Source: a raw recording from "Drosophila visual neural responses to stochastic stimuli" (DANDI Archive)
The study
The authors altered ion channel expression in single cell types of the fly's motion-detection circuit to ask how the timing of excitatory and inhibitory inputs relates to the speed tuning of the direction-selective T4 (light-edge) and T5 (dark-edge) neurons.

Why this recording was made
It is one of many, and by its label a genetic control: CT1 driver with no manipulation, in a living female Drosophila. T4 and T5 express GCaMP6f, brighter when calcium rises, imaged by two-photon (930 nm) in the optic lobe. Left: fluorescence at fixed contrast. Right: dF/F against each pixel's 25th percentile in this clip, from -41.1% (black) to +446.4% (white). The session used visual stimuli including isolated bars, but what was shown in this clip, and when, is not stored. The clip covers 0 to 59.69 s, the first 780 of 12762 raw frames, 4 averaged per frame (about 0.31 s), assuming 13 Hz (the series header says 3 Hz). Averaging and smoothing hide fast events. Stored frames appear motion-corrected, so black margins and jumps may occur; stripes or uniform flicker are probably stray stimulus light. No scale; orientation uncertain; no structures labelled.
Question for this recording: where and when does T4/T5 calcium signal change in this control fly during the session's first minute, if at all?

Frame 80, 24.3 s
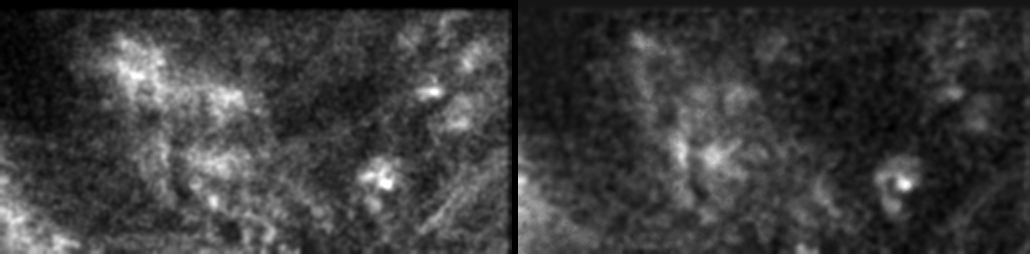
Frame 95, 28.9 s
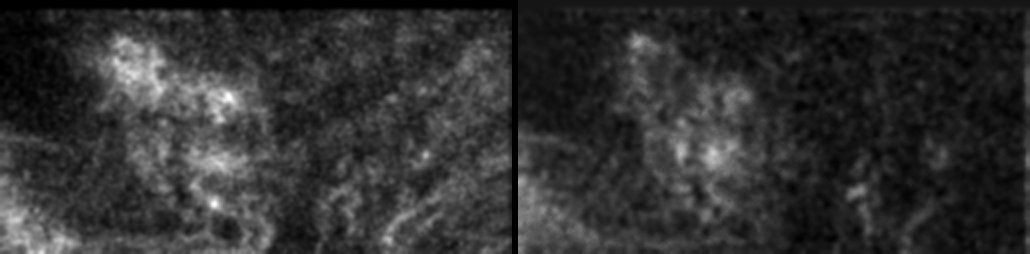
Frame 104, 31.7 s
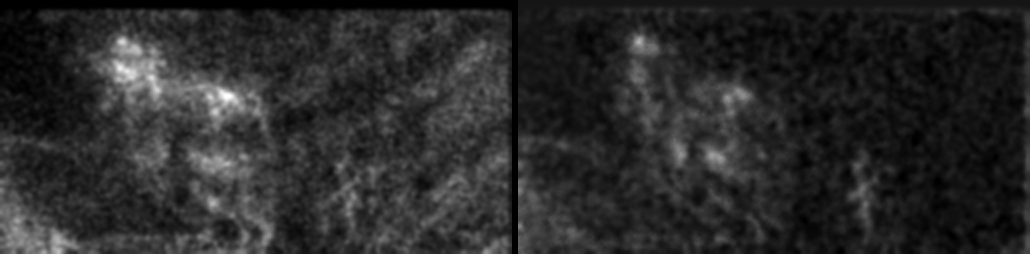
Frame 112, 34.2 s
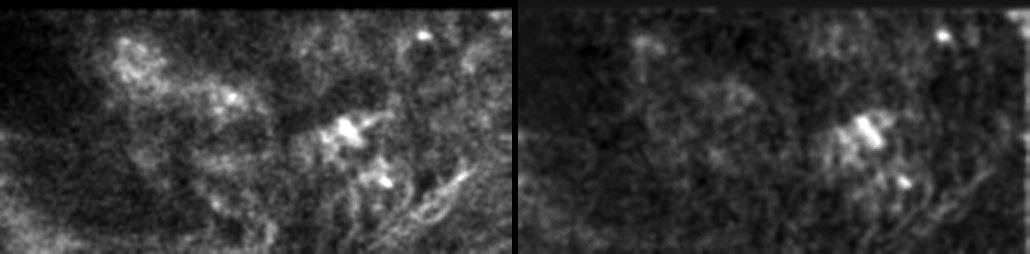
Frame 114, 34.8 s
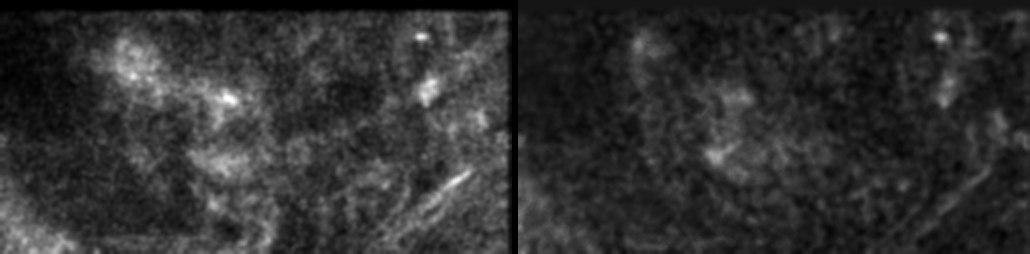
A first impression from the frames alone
Fixed cluster is active repeatedly without a travelling wave, mainly in the windows between same-direction waves. Seen in frames: the cluster is bright at about 22-25 s. It then recurs at about 36.3, 39.1, 42.5-43.1, 44.0 and 46.2 s in nearly the same spot-and-loop arrangement, while most of the neuropil is quiet. These times fall between the waves at 12 and 24.6 s, and between those at 34 and 46.5 s. The cluster collapses at 25.2 s and breaks up at 46.5 s, as each second wave arrives. Established: T4/T5 respond mainly to local motion, so repeated activity without a sweep needs another cause. Inference: an edge or bar may rest in this receptive field while small movements of the fly's retina or body shift it irregularly. Alternatives are local stimuli such as isolated bars, spontaneous activity, or small focus changes.

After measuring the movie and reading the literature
Tiny cluster flickers while the screen seems bright
In a living fly's motion-detecting circuit, one fixed small patch turned on irregularly during two roughly 12-second periods when stray light suggests the screen was bright, and was almost silent in the darker periods around them, although no wave of activity was passing over it.

What could not be tested comes first: the stimulus, the eye and the body were not stored for this clip, so the cause of this activity is open, and the one available proxy, frame shift, gave inconsistent answers.

T4 and T5 cells report moving light and dark edges, so a small patch active for many seconds with no sweep crossing it deserves an explanation. The patch is real. A spot with a loop and a thin tail beside the fibre bundle recurs with the same shape in nearly the same place. Its local contrast averages 187 and 238 units at 14-23 and 36-45 s, and 29, 18 and -2 in the windows around them. It is on in 75 of 80 stored frames inside the two active periods and 11 of 115 outside. Searching the whole field with the windows rotated in time never found a focus as strong (0 of 172). The reader's peak times hold, but activity starts weakly at 12.6 s and is continuous with irregular peaks.

The same two windows have fixed foci of their own in two other control flies, clearly in rec_15982194 and weakly in rec_15982691; two manipulated flies show none and one movie was unusable. That is 3 of 5 usable movies. I infer that the windows are bright screen, from stray light in dark pixels: it follows the schedule in three movies directly, but in this movie and rec_15982194 only by one of the measures used. The intervals from 25.5 to 34 s and after 47 s are also between waves and nearly silent, so "between waves" is not enough.

Why the peaks are irregular is unsettled. A stationary border jittered by small eye or body movement is the most economical account; small retinal saccades at a still scene are known to activate downstream motion-sensitive cells (PMC10103069). The patch correlates with frame x-shift (r -0.55, -0.31), but not with shift speed, a second focus reverses sign, and the second fly shows nothing. A tonic light-driven input is possible, as Mi1 holds a plateau in light (PMC13211874). A local stimulus is not excluded: one neighbouring direction follows the patch in both windows.

Averaging four frames and smoothing could merge fast bursts into what looks continuous, and hide a fast local sweep; they cannot create a fixed patch that switches with two windows. One optical plane cannot show whether it is one cell. The first minute gives only two active windows, so the gating rests on two repeats per fly.

The source paper could not be opened; the record is silent. I judge this a sound observation of a probably ordinary kind: ongoing, state-dependent activity at a still screen.

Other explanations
1. Programmed local stimulus (bars, flicker) in the windows, about 25%. For: isolated bars were used in the session; onset-aligned traces of the two windows correlate 0.45 here and 0.67 and 0.29 in two foci of rec_15982194 (-0.08 in this fly's second focus). Against: high-passed traces show no consistent agreement between flies (r -0.45 to 0.24). Neighbour test: eight points 42 px away show no consistent lag; one direction correlates in both windows, 0.56 at 3 frames and 0.36 at 1 frame, so a slow local sequence there is not excluded.
2. Spontaneous activity unrelated to vision, about 5%. For: irregular, no rhythm. Against: two-window gating in 3 of 5 movies beyond all rotated controls.
3. Focus or lateral shift, about 5%. For: x-shift correlation, drift near 21 s. Against: one-frame onset with three of four references level; 0.9 px shift SD in the second window.
4. Stray light, below 2% for the patch. The offset is about 15-30 units against 200-470. It does explain most of the broad bright/dark difference across the field, for example in rec_15982691, rec_15983224 and rec_15982695.
5. The reader's form, "between same-direction waves": right in timing but incomplete, since 25.5-34 s and after 47 s are also between waves and nearly silent.

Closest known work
Nearest opened: PMC10103069 (passages). Drosophila make small retinal saccades at stationary scenes and these activate HS/VS lobula plate cells. Same: activity without screen motion. Differs: downstream wide-field cells, patch clamp, eye measured. Left as new: a description of single small T4/T5 foci gated by a screen state; no new mechanism.
PMC13211874 (passages): Mi1 has an ON transient then a sustained plateau; T4 full-field ON responses are restrained by C2 and C3. Same: light-dependent drive able to reach T4. Differs: averages over 5 s flashes. It starts T4/T5 recordings with ON and OFF edges for cell selection, in another laboratory, which resembles the schedule inferred here.
PMC8371135 (passages): T5 responds to static as well as moving bars; trial averages.
PMC5582866 (passages): T4/T5 respond to single-column flicker without motion; brief pulses.
PMC8769539 and PMC10522332 (passages): nothing matching in the passages read.
From memory only, not retrieved by checks: T4/T5 responses to stationary patterns in fly illusory motion.

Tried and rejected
Could not be run: alignment to the stored stimulus, eye or body tracking, blank-screen control, later repeats.
Rejected or inconclusive: frame-shift explanation (inconsistent between foci and flies); shared fine timing between flies; periodicity (autocorrelation near zero by about 1 s in 36-46 s); travelling sequence in neighbours (no consistent lag, one direction positive in both windows); stray light as source of the patch. Gated foci in rec_15983224 (0.082) and rec_15982695 (0.096) are below their rotated-window 95th percentiles (0.172, 0.204). These two carry CacRNAi and Slo manipulations while the three positives are CT1 controls, but with one fly each and different planes no genotype claim is made.
My first version said reference structures did not step and that neighbours show no sequence; the first was too broad and the second had not been measured. Both are corrected above.

